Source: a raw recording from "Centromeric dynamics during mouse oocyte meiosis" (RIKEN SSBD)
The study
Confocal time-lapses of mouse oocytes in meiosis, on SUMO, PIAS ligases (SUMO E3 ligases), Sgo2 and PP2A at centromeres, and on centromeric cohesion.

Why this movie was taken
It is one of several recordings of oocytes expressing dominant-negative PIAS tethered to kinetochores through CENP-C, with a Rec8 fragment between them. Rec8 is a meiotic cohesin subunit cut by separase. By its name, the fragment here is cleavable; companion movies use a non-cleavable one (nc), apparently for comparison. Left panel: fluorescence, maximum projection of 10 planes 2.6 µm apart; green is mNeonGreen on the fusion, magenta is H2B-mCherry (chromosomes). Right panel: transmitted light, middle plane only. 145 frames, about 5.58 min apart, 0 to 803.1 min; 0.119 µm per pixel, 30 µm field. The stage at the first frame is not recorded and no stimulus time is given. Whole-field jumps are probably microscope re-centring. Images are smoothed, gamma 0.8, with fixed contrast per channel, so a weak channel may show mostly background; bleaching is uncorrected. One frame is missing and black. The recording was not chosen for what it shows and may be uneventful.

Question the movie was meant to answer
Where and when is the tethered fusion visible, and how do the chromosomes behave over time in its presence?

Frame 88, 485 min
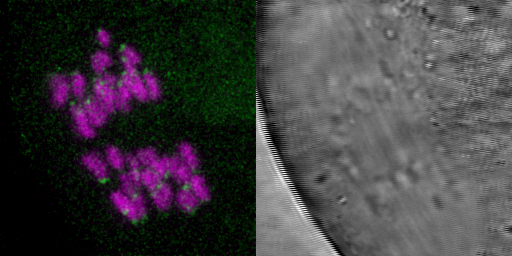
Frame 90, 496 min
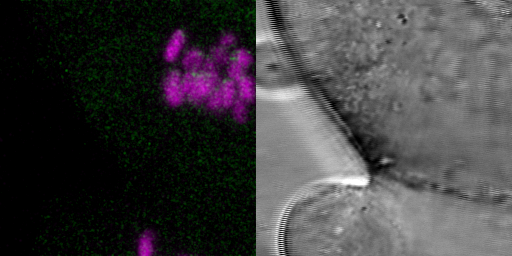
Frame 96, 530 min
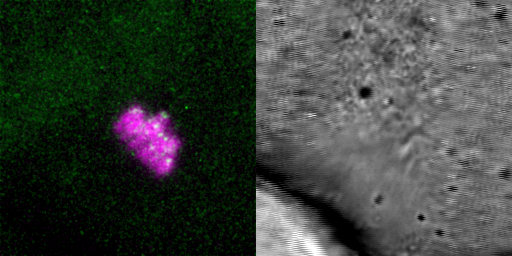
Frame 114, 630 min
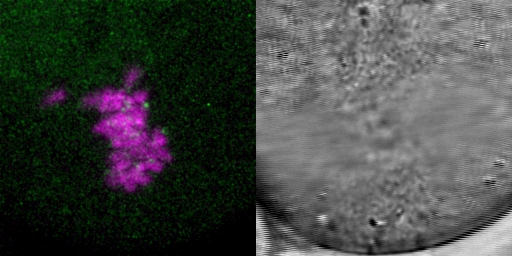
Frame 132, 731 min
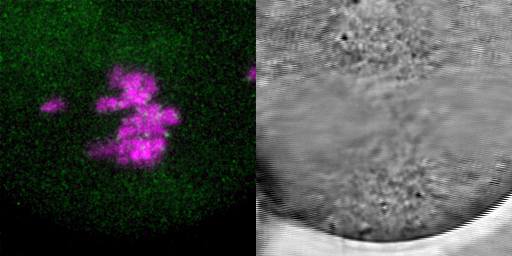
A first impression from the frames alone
Centromeric mNeonGreen falls after homologues have already parted, and a resistant fraction stays. Frames and notes: homologues separate between 480 and 485 min. At 485 min the foci dim almost in step with H2B-mCherry, and only by 496 min do they fall to about half relative to it. They do not recover, and sparse foci remain to 803 min. Established: separase must cut arm Rec8 before homologues part, and Sgo2-PP2A opposes Rec8 cleavage near centromeres. Inference: the kinetochore-held Rec8 fragment may be cut later or less completely than arm cohesin, so it may partly sense local protection. That would make the construct a readout of centromeric protection as well as a way to release PIAS. Depth change, bleaching, ordinary CENP-C turnover and the coarse interval remain alternatives, and one cleavable companion reportedly lacked this drop.

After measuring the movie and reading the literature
Tethered green tag dips, then returns, after anaphase
In one mouse egg a green tag on chromosome attachment sites dims as the chromosomes part and brightens again within about an hour, and the few comparison eggs do not agree well enough to show that any of it was cut late or protected from cutting.

What could not be tested comes first: no protector or separase perturbation, no unprojected stacks, and one non-cleavable oocyte that can be followed through anaphase. The source paper, apparently Ding et al. 2018 (cited), could not be read.

The fusion marks centromeres from nuclear envelope breakdown and fades by about 1-3% per frame through meiosis I in 4 of 4 oocytes followed, the non-cleavable one included. In the main movie homologues are together at frame 87 and apart at 88. Over mean H2B, foci are unchanged at 88 (1.02) and about 0.7 of the earlier level at 90. So a late step exists by that measure, nearer 30% than half. Four other measures disagree: raw foci are already at 0.76 at frame 88, focal green over total H2B at 0.89, and total green and background-normalised foci show no clear step.

The claim of no recovery fails for raw foci, which return to 0.99 by frames 96-101 and then settle at 0.65. Mean H2B doubles on compaction, which hides this. Foci remain to the end, above noise.

Among cleavable oocytes a fall occurs in 2 of 3 (L33, L36), and the delay in 1 of 3. L36 has already fallen to 0.61 in its first separated frame; L22 rises to 1.34; L31 keeps its foci and then leaves the field. Non-cleavable L16 dips to 0.77 in one clipped frame, then rises to 1.3-1.4. Its late level matches the main movie over H2B (0.64 and 0.69), but not in raw foci (0.98 and 0.65), so some extra loss in the cleavable movie is possible.

Some cleavage in L33 and L36 is likely but unproved, with one control and one exception. It would be what a cleavable tether is for, and Rec8 separase sensors in mouse oocytes are known. Reading the delay as Sgo2-PP2A protection is not supported. Published work reports that centromeric Rec8 is cleaved in meiosis I, and one excerpt mentions its delay to telophase; that keeps late cutting possible without showing it here.

Projection matters: planes 2.6 µm apart, chromosomes moving, and three frames (89-91) cut by the field edge could produce both the dip and the rise. Total green over H2B rises between divisions in 3 of 4 oocytes, foci in 2 of 4; compaction is not excluded. Unprojected stacks of more oocytes of both kinds would decide.

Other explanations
1. Delayed, incomplete cleavage reporting Sgo2-PP2A protection. For: L33 over mean H2B (1.02 at frame 88, 0.69 of pre at frame 90); L31 keeps foci in its first separated frame; the excerpt of PMC8629431 speaks of centromeric Rec8 cleavage being delayed until telophase I while some pericentromeric Rec8 is protected beyond it. Against: L36 is already at 0.61 at 20.4 µm, though that frame may be later in anaphase; L22 does not fall; four other measures in L33 give no late step. Protection itself is untested. About 0.1.
2. Optics, movement and clipping alone. For: H2B mean and green background fall with the foci at 88-90; non-cleavable L16 dips to 0.77 in its own clipped first separated frame. Against: the mean-H2B-normalised fall in L33 persists; averaged focus width is unchanged through frame 89 (1.7-2.0 px), with 1.43 at frame 90. About 0.3 as the whole account.
3. Gradual loss (bleaching, CENP-C turnover, mRNA decline or depth). For: 4 of 4 oocytes lose 1-3% per frame before anaphase, the non-cleavable one included. Against: too slow for a step within three frames. A contributor to the low late level.
4. H2B compaction as the reason no recovery was seen. For: mean H2B about doubles while raw foci return to 0.99. Against: in L36 raw foci recover only to 0.75.
5. New uncleaved fusion binding after separase is switched off. Fits the rise in L33 and L36, but L16 brightens too. Not testable here; about 0.3 as a contributor.

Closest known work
Nearest opened: PMC12017502 (passages read): chromatin-bound Scc1 and Rec8 (residues 297-506) separase sensors live in mouse oocytes, aligned to polar body extrusion. Same: a separase-cut fluorescent tether in meiosis I. Differs: on H2B, ratiometric, no CENP-C or PIAS. Left as possibly new: timing of a CENP-C-tethered fragment, which these movies do not establish.
PMC8629431 (passages read): concludes centromeric Rec8 is cleaved in meiosis I; an excerpt mentions its cleavage being delayed until telophase I in some condition I did not read in full. Same: centromeric Rec8 cleavage, mouse oocytes, eGFP-CENP-C as marker. Differs: endogenous Rec8, no tethered fragment in the passages read.
PMC12436617 (passages read): Scc1 cleavage sensor; cites Ding 2018 for SUMO/PIAS. Differs: not at the kinetochore.
PMC9656630 (passages read): review; Rec8 sensor cleavage needs Ser482 phosphorylation by Aurora B/C, so a sensor can depend on phosphorylation. Differs: no CENP-C tether in the passages read.
PMC8013787, PMC5612927: abstracts only.

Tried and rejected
Top-20 foci in both stages exaggerated the drop, since one set has half the centromeres; replaced by 20 before and 10 after. At the first separated frame 20 foci over both sets were used even where a set was clipped, so L36, L31 and L16 there are uncertain. Focus width did not show blurring through frame 89. H2B bleed-through was rejected as the cause of later brightening, since it would keep green/total H2B constant. L20 after frame 103 and L31 after 54 are unusable. Bootstrap intervals treat frames as independent and describe one oocyte each. Maximum projection of 10 planes 2.6 µm apart could by itself lower foci that fall between planes or raise them when chromosomes pile up, so it could have produced both the dip and the rise; display smoothing and gamma could not be fully undone. No test here separates these from cleavage.

